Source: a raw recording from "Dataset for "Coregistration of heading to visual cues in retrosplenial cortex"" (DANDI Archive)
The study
The authors use two-photon calcium imaging in awake, head-fixed mice inside a round, air-floated chamber with visual cues on its wall. They ask how posterior dysgranular retrosplenial cortex relates the sense of heading to visual landmarks. Heading is changed by a motor turning the chamber, by the mouse moving it, or by turning the mouse itself.

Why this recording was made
It is one of many, and was not selected for what it shows. Here female mouse SKKS091 is slowly turned by its head plate inside a still chamber (first rotation block; cue positions and exact lighting not recorded here). Excitatory neurons express GCaMP6s (Slc17a7-Cre transgenic); brightening reports calcium rises from firing. One grey fluorescence panel, 1.63 µm per pixel, 150 frames, 0-59.6 s, about 0.4 s apart. Heading stays at 0 degrees until at least 4.5 s, reads 14 degrees at 6 s, then advances about 12 degrees per second; a full turn is completed at 35.2 s, and the clip ends during the second. Each frame averages four raw frames after being digitally turned back and shifted to match the first, so edges and shading rotate and focus may vary with angle. Light smoothing, fixed contrast, no bleaching correction; the excerpt covers raw frames 1-600 of 5100.

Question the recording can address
Does the fluorescence of individual cells change as the mouse's heading changes, and if so, when and where?

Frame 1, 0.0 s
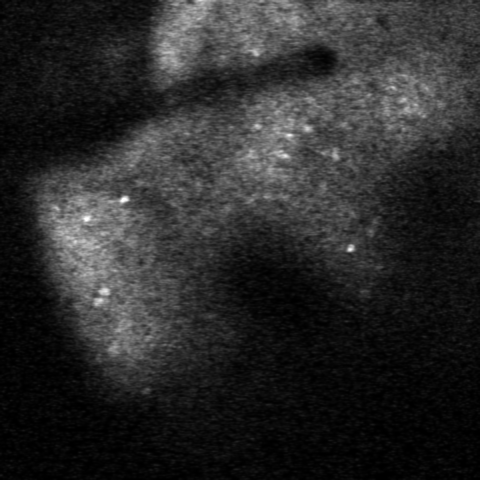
Excitatory neurons in the posterior dysgranular retrosplenial cortex sit where two streams meet: a heading signal, known from other work to reach this region through the anterior thalamus and to be updated by vestibular input, and visual input about landmarks. In other studies, some of these cells fire over a limited range of headings, while others follow visual cues. Turning the mouse itself inside a still chamber will engage the balance organs and sweep the scene across the eyes together, so this block alone cannot separate the two sources. GCaMP6s reports spiking through calcium and fades over a second or more, so at 12 degrees per second a response will trail its true heading by some degrees.

For now the mouse is still, at heading 0. The tissue glows diffusely, mostly from neuropil, the mesh of dendrites and axons, and a large vessel, probably on the surface, crosses it as a dark unlabelled band. A few compact cells stand out: two separate ones and a touching pair in the close-up, one isolated cell across the field, and a looser group below the vessel. They may be firing or may simply have high resting fluorescence; one frame cannot tell. Most neurons are indistinct from the neuropil, suggesting little strong activity, although the dim areas could hide responses.

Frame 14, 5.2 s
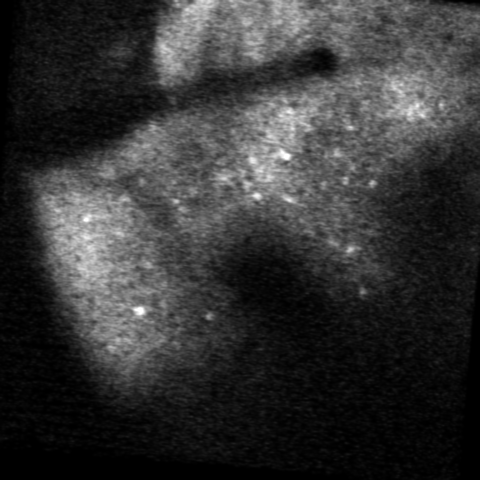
The set of visible neurons changes abruptly as rotation begins, and activity and a jump of the imaging plane are probably both involved. Until 4.4 s, with the mouse still, the fine cell pattern is stable and only a handful of neurons change: the touching pair fades unevenly, one of them returning by 4.0 s and looking ring-like at 4.4 s (GCaMP6s kept out of the nucleus), so these were probably active cells rather than just brightly labelled ones. By 5.2 s the tilted frame edge shows that turning has started. The neuropil brightens, several cells light up below the vessel, and a new strong one appears near where the pair was.

So many cells rising within a few degrees of heading 0 could be a response to movement onset, through vestibular drive, sweeping visual input or arousal, and looks less like heading tuning. But cells are lost in the same second: the steady bright cell nearest the vessel is gone within 0.8 s, abrupt for GCaMP6s decay, and the pair and other far-patch cells drop out with it. Losses and gains together are what a small axial step of the brain would give, so onset firing cannot be read cleanly here.

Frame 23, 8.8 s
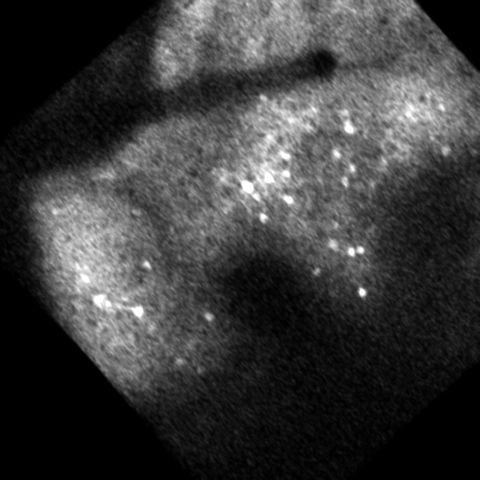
Activity passes to different neurons as the mouse keeps turning, so movement onset alone cannot explain what we see. At 6.4 s, near heading 19 degrees, cells brighten in the middle of the field below the vessel. By 7.2 s, near 28 degrees, two more nearer the vessel and a pair farther away have joined them. Most stay bright through 8.0 s, then several dim by 8.8 s, near 47 degrees, while a cluster beside them flares along with its neuropil. Far across the field, a cell bright at 5.2 s fades and relights as a neighbour appears, with a thin process visible between them.

Staggered, cell-specific rises fit heading tuning or landmarks crossing the view, with GCaMP6s blurring each onset and offset. The joint flare in two distant patches suggests a shared input, perhaps arousal, or a tilt of the focal plane. The vessel stays sharp, but a small tilt could still swap cells. The same cells returning at these headings, around 37 s, would favour a heading-linked cause, though focus that varies with angle would repeat too.

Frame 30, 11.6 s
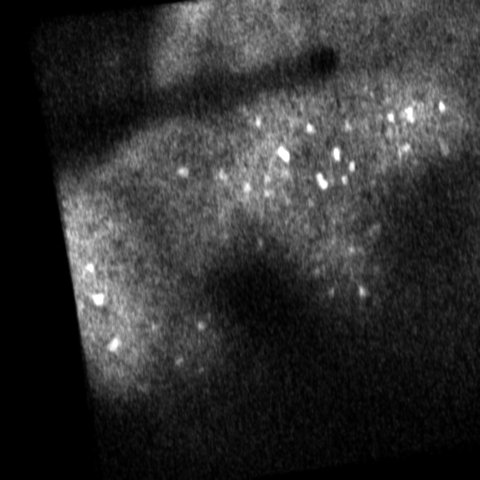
Activity keeps moving to new neurons as heading advances from about 47 to 81 degrees, but this handover is partly synchronous, which weakens a purely heading-based reading. The middle cluster stays bright to 9.6 s (about 57 degrees), then fades over the next second or so, while a neighbour nearer the vessel strengthens from 10.4 s. Another cell lights up strongly by 11.2 s, and a group beyond the vessel's dark end brightens from 10.8 s. These staggered rises fit cells with different preferred headings or landmarks.

Across the field, one neuron stays bright throughout. Its partner collapses between 9.6 and 10.4 s and the process joining them disappears, while a different cell appears nearby. GCaMP6s rarely clears that fast from a bright cell, so a small focal shift is probably contributing here. The neuropil also dims by 11.6 s, consistent with less shared drive or with altered focus. Persistent cells show that the change is not a uniform loss of signal.

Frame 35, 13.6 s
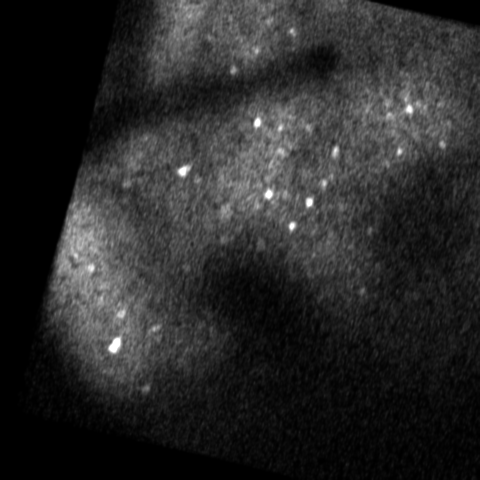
Different neurons come and go as heading advances from about 81 to 105 degrees, and some of these transitions are slow enough for calcium signals, although pace alone does not show that firing caused them. Across the field, the middle cell of the bright trio fades stepwise over about 2 s while its neighbour nearer the frame edge dims more slowly, a course compatible with GCaMP6s decay after firing stops. The third stays bright, so the patch is not uniformly losing signal. The isolated cell between this patch and the vessel strengthens progressively. In the middle cluster, two cells on the side away from the vessel build from about 12.8 s. A preferred heading or landmark could be arriving, but a plane drifting slowly through the tissue would also take somata at different depths one by one.

The last step is different: between 13.2 and 13.6 s, several long-bright cells of that cluster dim together while a neighbour beside them jumps in brightness. Such a fast, joint exchange probably includes a focal shift. If the plane moves here in a step, it may also be creeping between steps, so the gradual changes are only weak evidence for heading-linked firing.

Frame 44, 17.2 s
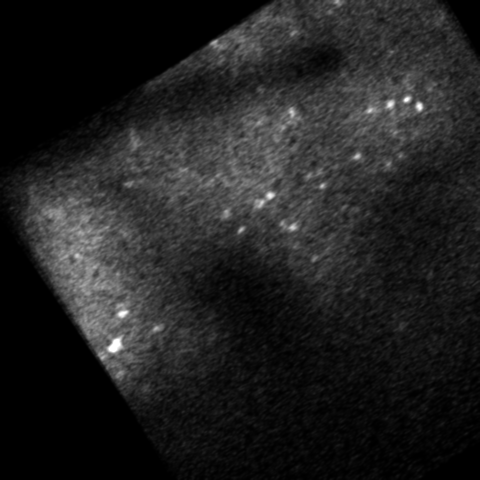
The set of bright neurons keeps changing as heading advances from about 105 to 148 degrees, with the clearest staggered appearance in the group beyond the vessel's dark end. There, the outermost neuron is bright by 15.2 s, a neighbour strengthens by 16.0-16.4 s (about 134 degrees), and further cells join by 16.8 s, forming a row of four still lit at 17.2 s. Successive preferred headings or landmarks could do this. So could a slightly tilted plane sliding across a row of somata that lie at different depths.

Across the field, two neighbours are bright from 14.4 s (about 115 degrees). One peaks then and is already weaker by 15.2 s; the other peaks at 14.8-15.2 s. Their rises differ, but both are lost by 16.8 s. The isolated cell between this patch and the vessel weakens from about 15 s.

Between 16.0 and 16.8 s, that cell disappears and several middle-cluster cells dim sharply as others emerge, so focal change probably contributes much of this exchange. The brightest far-patch neuron persists throughout, so it shows no narrow heading preference here; sustained firing or high resting fluorescence could explain it.

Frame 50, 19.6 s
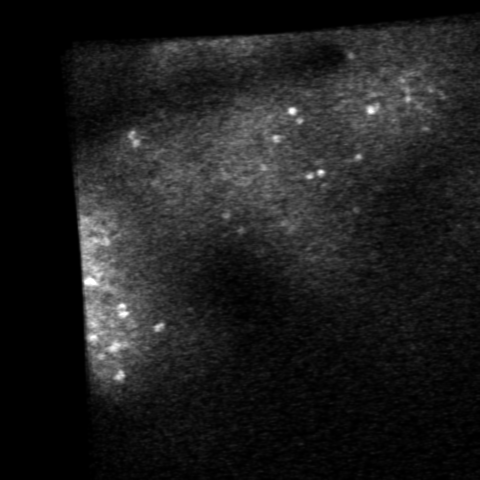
Neurons continue to replace one another as heading advances from about 148 to 177 degrees. In the row beyond the vessel's dark end, the outer neurons lose signal at different times while the innermost strengthens until it dominates from 18.8 s. Successive heading or landmark preferences could produce this, but so could the plane leaving the outer somata while it meets the inner one. Closer to the middle, one neuron near the vessel brightens at 17.6 s and stays lit. Another appears beside it by 19.2 s.

The far patch's persistently bright neuron drops to about half between 17.6 and 18.4 s but does not vanish. That is faster than GCaMP6s usually clears and would be expected if the plane left the centre of its soma, so the drop does not rule out high resting fluorescence. A neighbour flares at 18.4 s, and a cell near the frame edge builds from 18.0 s. The middle cluster's brightest cells also vanish within 0.8 s as a pair nearby emerges. With fine processes surfacing where the outer row cells were, a shift of focal plane probably accounts for much of this exchange.

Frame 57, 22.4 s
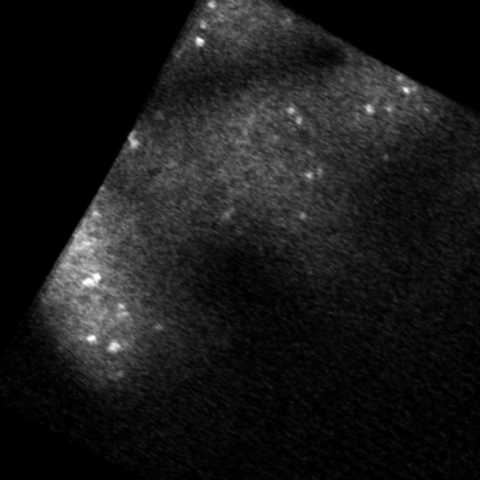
Neurons keep replacing one another as heading advances from about 177 to 211 degrees, but more gradually than before. In the far patch, the isolated cell on its inner side fades over about 1.2 s, consistent with GCaMP6s clearing after firing stops. A cell near the frame edge strengthens from 20.0 s, and another lights up at 20.4 s against an already bright neighbour; all three then stay bright. Heading or landmark input may favour them now. Across the vessel, a neuron is faint at 20.8 s and bright by 21.6 s at a spot already in view, so it did not merely rotate into the field.

In the middle, one of a neighbouring pair fades while the other persists, so they do not share one signal. Beyond the vessel's dark end, a fresh group appears near the outer row by 20.4 s, but these are different somata, roughly 10 to 40 µm from the row cells, which stay dark. New cells close beside ones just lost are what a plane moving to another depth would reveal, although new recruitment is possible. Several cells dip together at 20.8 s and recover by 21.6 s, so a brief focal change probably still contributes.

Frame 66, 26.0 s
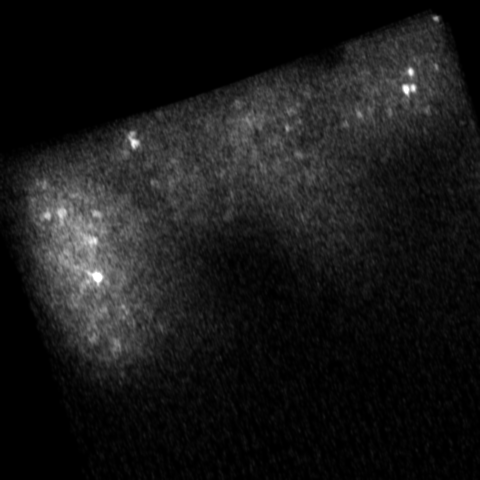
Fewer neurons are visible as heading advances from about 211 to 254 degrees, with neighbours taking opposite courses. The tissue away from the far patch also dims and the large vessel's outline blurs, so the plane probably now lies deeper or at a different tilt, and fewer bright cells need not mean less firing. In the far patch, one of a touching pair fades over about 1.6 s, slowly enough for GCaMP6s decay, while its partner strengthens and stays bright with a thin process, probably a dendrite, visible from 24.0 s. The process could show calcium rising along the neurite or simply a plane that now includes it. A cell nearer the vessel builds from 23.6 s, while the two on the patch's opposite side weaken gradually. Heading or landmark preferences could explain these staggered changes, as could slow movement in depth.

Beyond the vessel's dark end, the inner row cell fades by 24.8 s. A neuron nearer the frame edge stays bright, and another becomes distinct beside it by 25.6 s. The trio's third member entered the view only around 24.0 s, like two cells at the far patch's margin, so their firing onsets are unknown. The middle cells dim together by 23.2 s, too synchronously to exclude a focal shift.

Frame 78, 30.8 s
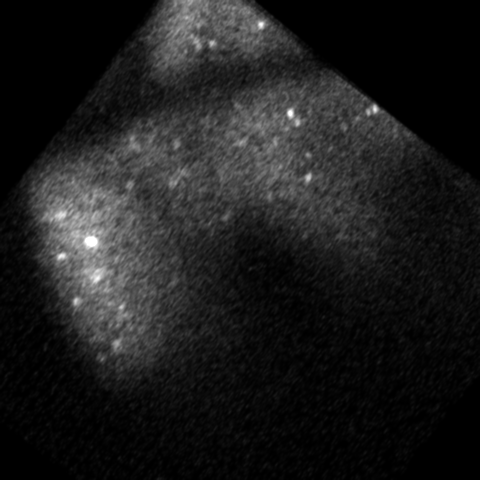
Neurons seen a few seconds ago begin to come back as heading advances from about 254 to 309 degrees. The neuron near the vessel that was bright from about 17 to 22 s (150-205 degrees) strengthens again from 28.4 s, near 279 degrees, and nearly half the cells visible around 30 s lie where cells lay at 22-24 s. So many returning together at other headings suggests that the imaging plane has turned back through the same depth, more than that these cells share a second preferred heading.

In the far patch, a cell just visible at 26.0 s strengthens from about 28-29 s to become the brightest by 30.8 s. Its long-bright neighbour, the one with the thin process, stays strong to 30.0 s and then dims. Two cells on the patch's outer side join at different times, near 28.4 and 30.0 s. The pair beside the vessel fades over roughly 3 s, slowly enough for GCaMP6s clearance after firing wanes. In the middle, another neuron strengthens by 30.8 s.

All these cells lay within view before they changed and their courses overlap, so some may reflect firing. The bright trio beyond the vessel's dark end leaves the imaged area by 28.4 s, and cells across the vessel re-enter, so neither says when firing stopped or began.

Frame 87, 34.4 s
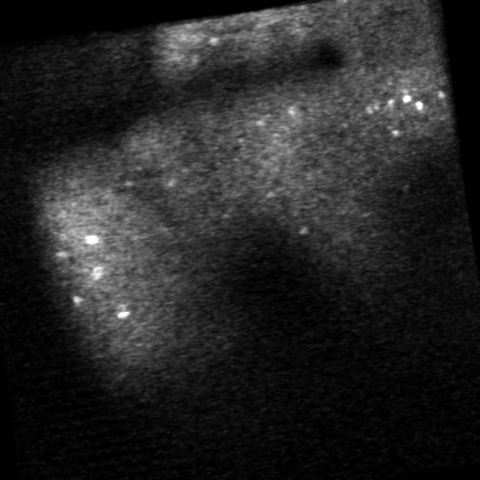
The row of neurons beyond the vessel's dark end returns as heading advances from about 309 to 350 degrees, and it returns in reverse. On the way past 15-20 s the outermost cell lit first and the innermost stayed longest; now the innermost is bright first, near 30-33 s, and the outer cells join by 32.4-33.6 s as the turning edge uncovers them, while the innermost dims after 32.8 s. The same positions lit at 120-170 degrees are thus lit again near 350. The turning edge hides the outer onsets, but a plane travelling back through this tissue explains the reversal better than firing order does.

In the far patch, the inner-side cell that was bright around 16-20 s builds again from 31.2 s and is strong from 33.2 s. The patch's brightest cell stays strong throughout. One neighbour brightens around 32.0-32.8 s and then dims, looking ring-like by 34.4 s, as nuclear-excluded GCaMP6s would. An outer cell fades after 33.2 s. In the middle, one neuron flares at 32.0 s and declines over about 2 s, a pace calcium clearance allows, while the cell bright since before 30.8 s weakens from 33.2 s. Some of these individual courses may be firing, but the returning set is mostly one of depth.

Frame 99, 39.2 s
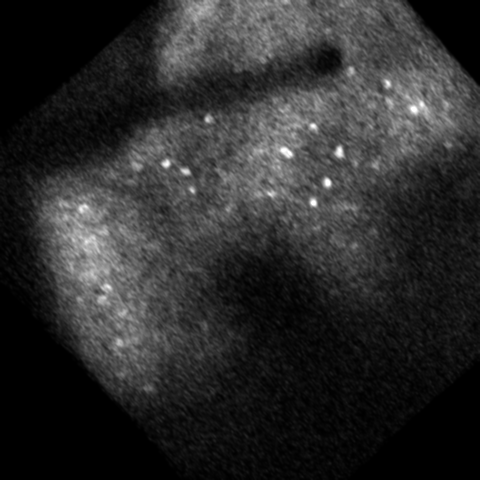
Neurons enter the second turn, from about 350 degrees past 0 to 48, but those that appear are not the ones seen at these headings on the first turn. Two middle neurons bright by 34.8-35.2 s, near heading 0, were last bright from 10.4 to 17.2 s, at 65-145 degrees. The cells of 36.4 s match those of 17.2 s, and those of 38.4 s match 13-14 s. The tissue is being revisited in reverse order, at other headings, as expected if the imaging plane is retracing its path in depth.

By 39.2 s a middle cluster of at least five neurons has come up with somewhat brighter neuropil. It lies at nearly the heading of the cluster flare at 8.8 s, but its cells are different: they are the ones seen around 12-14 s, near 90-110 degrees. It is therefore no sign of repeated heading-linked firing. The new cells join two of the three middle-row cells already lit, while the far patch's brightest cell vanishes within 0.4 s, too quickly for GCaMP6s clearance.

Slower changes remain possible firing: one far-patch neuron fades over about 2 s from 34.4 s, and two middle-row cells strengthen by 38.4 s.

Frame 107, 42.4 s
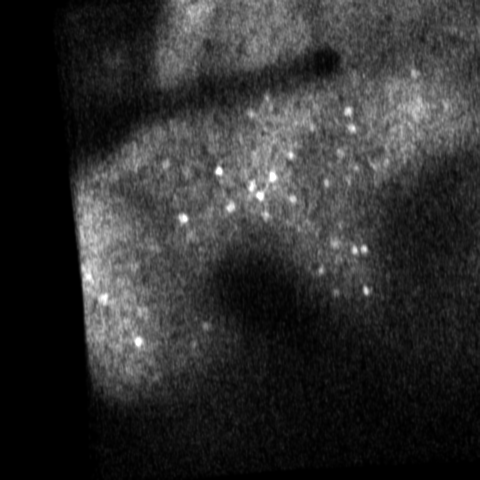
The middle cluster that flared at 8.8 s comes back at 42.4 s, as heading advances from about 48 to 86 degrees in the second turn, but it does so near 84 degrees instead of 47. With it return the blunt-end pair and the tight group across the dark zone that were bright at 8-10 s. Individual cells therefore do reappear, at headings some 25 to 40 degrees later than before, and in the wake of those last seen at 11-14 s. A plane retracing its depth explains this reversed order; a fixed preferred heading or landmark does not. The cluster arrives as several other middle neurons dim between 42.0 and 42.4 s, again too jointly for firing alone.

Some changes are gradual enough for calcium: a far-patch neuron that strengthens from 40.8 to 42.0 s and a cell between that patch and the middle cluster that builds over the same period, both within view beforehand. An isolated inner-side neuron appears by 40.4 s and wanes by 42.4 s, slowly enough for GCaMP6s clearance. Another far-patch neuron jumps to full brightness between 40.4 and 40.8 s as cells nearby sharpen or vanish, which points to focus again.

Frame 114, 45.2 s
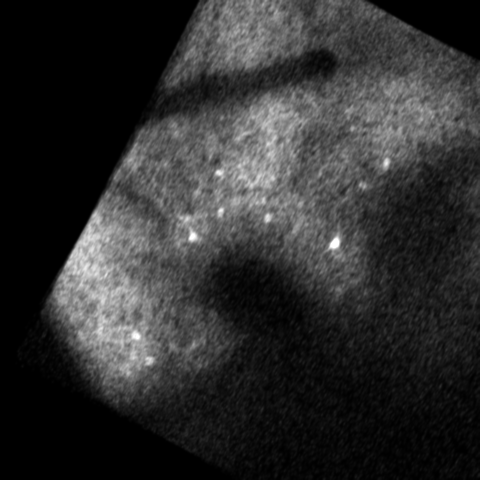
Movement of the imaging plane probably dominates this interval, as heading advances from about 86 to 120 degrees. Middle-cluster neurons and the pair near the vessel's blunt end hold steady to 43.2 s, then most dim or vanish together by 44.0 s, faster than GCaMP6s usually clears. Two adjacent cells beside the dark central zone then trade brightness back and forth: the outer one dims at 44.0 s, recovers for 44.4-44.8 s and dims again by 45.2 s, opposite to its neighbour. A thin dark vessel nearby becomes clearer and the large vessel's edge sharpens, which firing would not readily explain and which suggests a shallower plane. None of the cells seen at these headings on the first turn is recognisable, so focus is not simply locked to angle: it has drifted between turns.

Some firing changes may remain. One middle neuron fades over about 2 s, and another near the shaded margin on the blunt-end side builds from 44.4 s. A previously faint neuron across the dark zone is strong by 44.0 s and brightest at 45.2 s, but its onset coincides with the plane change, so heading tuning cannot be inferred.

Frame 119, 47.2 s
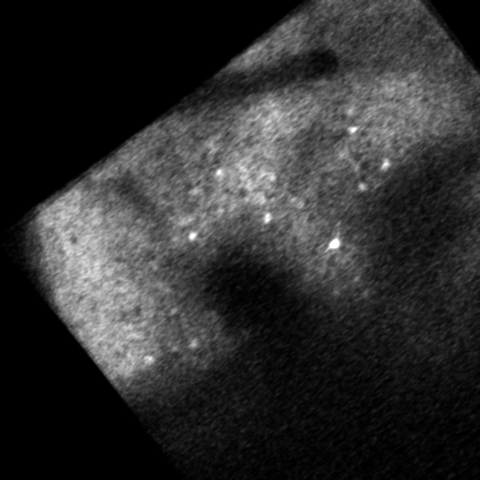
The network looks calmer than in the last interval as heading advances from about 120 to 144 degrees, and the clearest gradual change is in a neuron on the vessel's blunt-end side. It is barely visible at 45.2 s, distinct by 46.0 s and strongest at 47.2 s, within tissue already in view. But this position was also bright from 5 to 12 s, at roughly 10-90 degrees, and again at 42-43 s, near 80-95 degrees, so its return does not mark a single heading or landmark. A dimmer cell nearer the shaded margin also strengthens. The row recruited near 134-148 degrees on the first turn lay elsewhere and does not reappear.

Several middle neurons and one of the two far cells dip together at 45.6 s and partly recover by 46.0 s, too quickly for GCaMP6s clearance and renewed firing, so a brief focal shift is likely. That far cell then fades by 47.2 s while its neighbour persists. The brightest neuron across the dark zone stays strong, with fine processes visible, so its signal outlasts the earlier plane change; sustained firing or high resting fluorescence could explain it.

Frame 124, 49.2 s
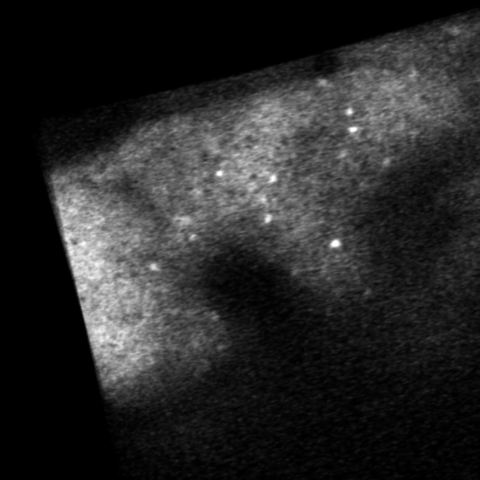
Neighbouring neurons keep taking different courses as heading advances from about 144 to 168 degrees. Near the vessel's blunt end, one neuron stays bright while the cell beside it, faint at 47.2 s, strengthens by 48.4 s and is clear at 49.2 s. Closer to the shaded zone, another neuron fades over about 2 s, a pace GCaMP6s clearance allows. Heading or landmark preferences could give such opposing courses. But the blunt-end pair was also lit together at about 25-65 degrees on the first turn and near 84 degrees earlier in this one, so neither cell marks a single heading. The pair that lit one after the other near 153-172 degrees on the first turn lies some 80 µm away and is not seen now.

Across the dark central zone, a neuron on its margin also fades gradually, while a separate one emerges from 48.4 s and is distinct by 49.2 s. Several middle neurons dip around 48.0-48.4 s and return together by 49.2 s, more like a focal shift than firing. The persistently brightest neuron loses its visible processes by 49.2 s as its soma stays bright, so the plane has probably moved slightly.

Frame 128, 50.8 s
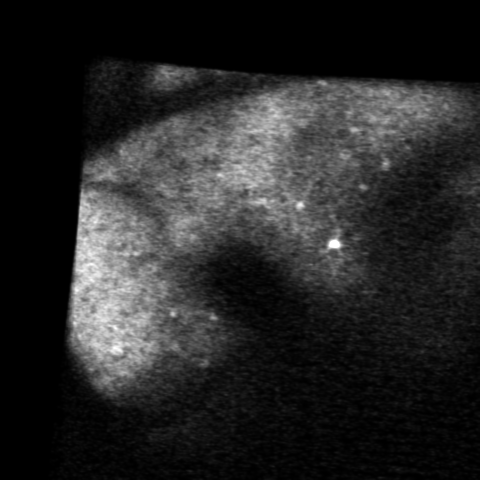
A group of neurons comes up past the thin curved vessel as heading advances from about 168 to 187 degrees, while other cells drop out mostly through what looks like plane movement. Two cells there become distinct by 49.6 s, one beside the dark central zone and one deeper in the bright neuropil, and a third, already faint, strengthens slightly. All three stay lit to 50.8 s. Sustained firing near this heading or landmark is plausible, but they emerge within 0.4 s as several middle neurons dim, so refocusing could also reveal them.

Between 50.4 and 50.8 s, the surviving middle neurons and the lone upper cell dim together while another neuron appears beside them. The brightest neuron's fine processes return and the thin vessel sharpens, which firing alone would not explain. The cells seen near these headings on the first turn are absent, so the plane now samples other tissue instead of returning to the same depth at the same angle. A neuron at the margin of the dark zone fades more slowly, by 50.8 s, and is the better candidate for firing that stopped.

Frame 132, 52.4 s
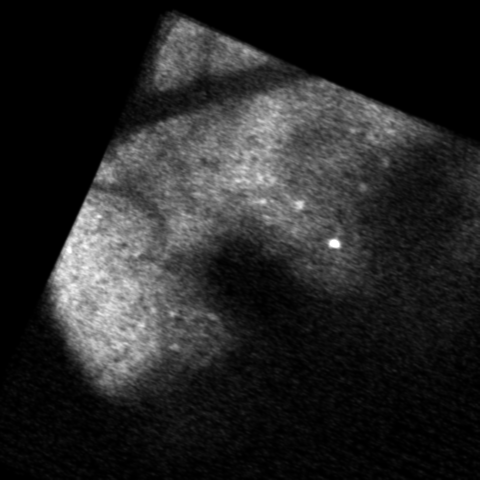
The imaging plane probably keeps shifting as heading advances from about 187 to 206 degrees, and little change looks like clear firing. Past the thin curved vessel, the two neurons beside the dark central zone both lose signal at 51.2 s and return together at 51.6 s, while the cell deeper in the bright neuropil vanishes within 0.4 s and stays gone. A joint dip and recovery that fast suggests movement in depth more than two cells falling silent and firing again.

A middle neuron dims at 51.6-52.0 s and recovers by 52.4 s as its neighbour becomes clearer, so firing and refocusing are hard to separate. The upper cell bordering the shaded margin fades over about a second, a better candidate for declining activity.

The tissue re-entering across the vessel shows no distinct bright neuron, although one lit there near 192-201 degrees on the first turn. Almost none of the other cells from that pass are visible either, so the plane has probably missed this one and its absence is no test of a repeatable response. The brightest neuron persists, arguing against uniform signal loss.

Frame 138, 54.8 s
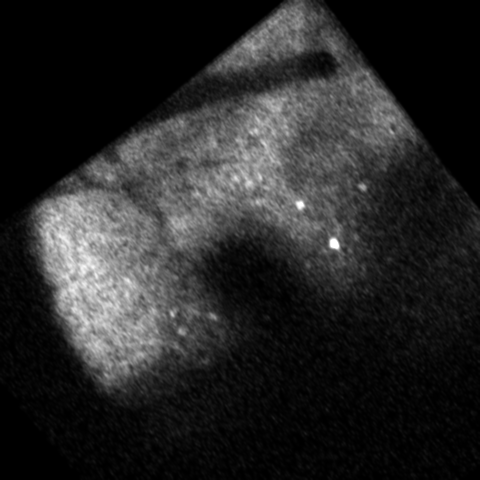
One middle neuron keeps a raised calcium signal as heading advances from about 206 to 235 degrees, while its neighbours switch too quickly to read as firing alone. Already recovering at 52.4 s, it is brighter by 52.8 s and remains lit at 54.8 s, alongside the persistently brightest cell. Sustained heading- or landmark-linked firing is plausible, although a plane that now cuts its soma better could do the same. The upper neuron bordering the shaded margin also becomes slightly clearer, so its earlier fade was not lasting.

Closer to the vessel, one or two neurons emerge by 52.8 s, a short row is distinct at 54.0 s, a different arrangement appears at 54.4 s, and most have dimmed by 54.8 s. GCaMP6s rarely clears that fast across several cells, so focal movement probably contributes. Middle cells dimmed together near 221 degrees on the first turn, but these survive to about 230, so the match is loose. Past the thin vessel, small cells come and go without a clear sequence.

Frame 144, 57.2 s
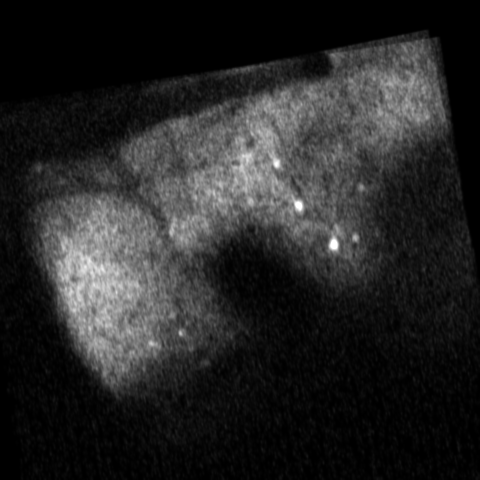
Two small additions appear within an otherwise sparse pattern as heading advances from about 235 to 264 degrees. In the line running from the persistently brightest cell toward the vessel, a third member is faint at 56.0 s, changes little to 56.8 s and is bright by 57.2 s. This is a return, since the same position was lit for one frame at 54.4 s and lost by 54.8 s, and both steps are faster than a gradual recruitment. A small cell beside the brightest one emerges from 56.4 s and is distinct by 57.2 s. Both lie in tissue already in view, and the middle neuron raised since 52.8 s stays lit beyond a brief dip at 55.2 s, so heading- or landmark-linked firing is possible, but not favoured by these abrupt steps.

Focus is still drifting: a thin process shows clearly on the brightest neuron at 56.4 s and then fades from view, and a small dark spot and a thin dark line, probably vessels, come into view among these cells. The cell at the shaded margin holds to 56.8 s and weakens at 57.2 s, a single step too short to call a response. Past the thin curved vessel, the neuron beside the dark zone fades over about 2 s, a pace GCaMP6s clearance allows.

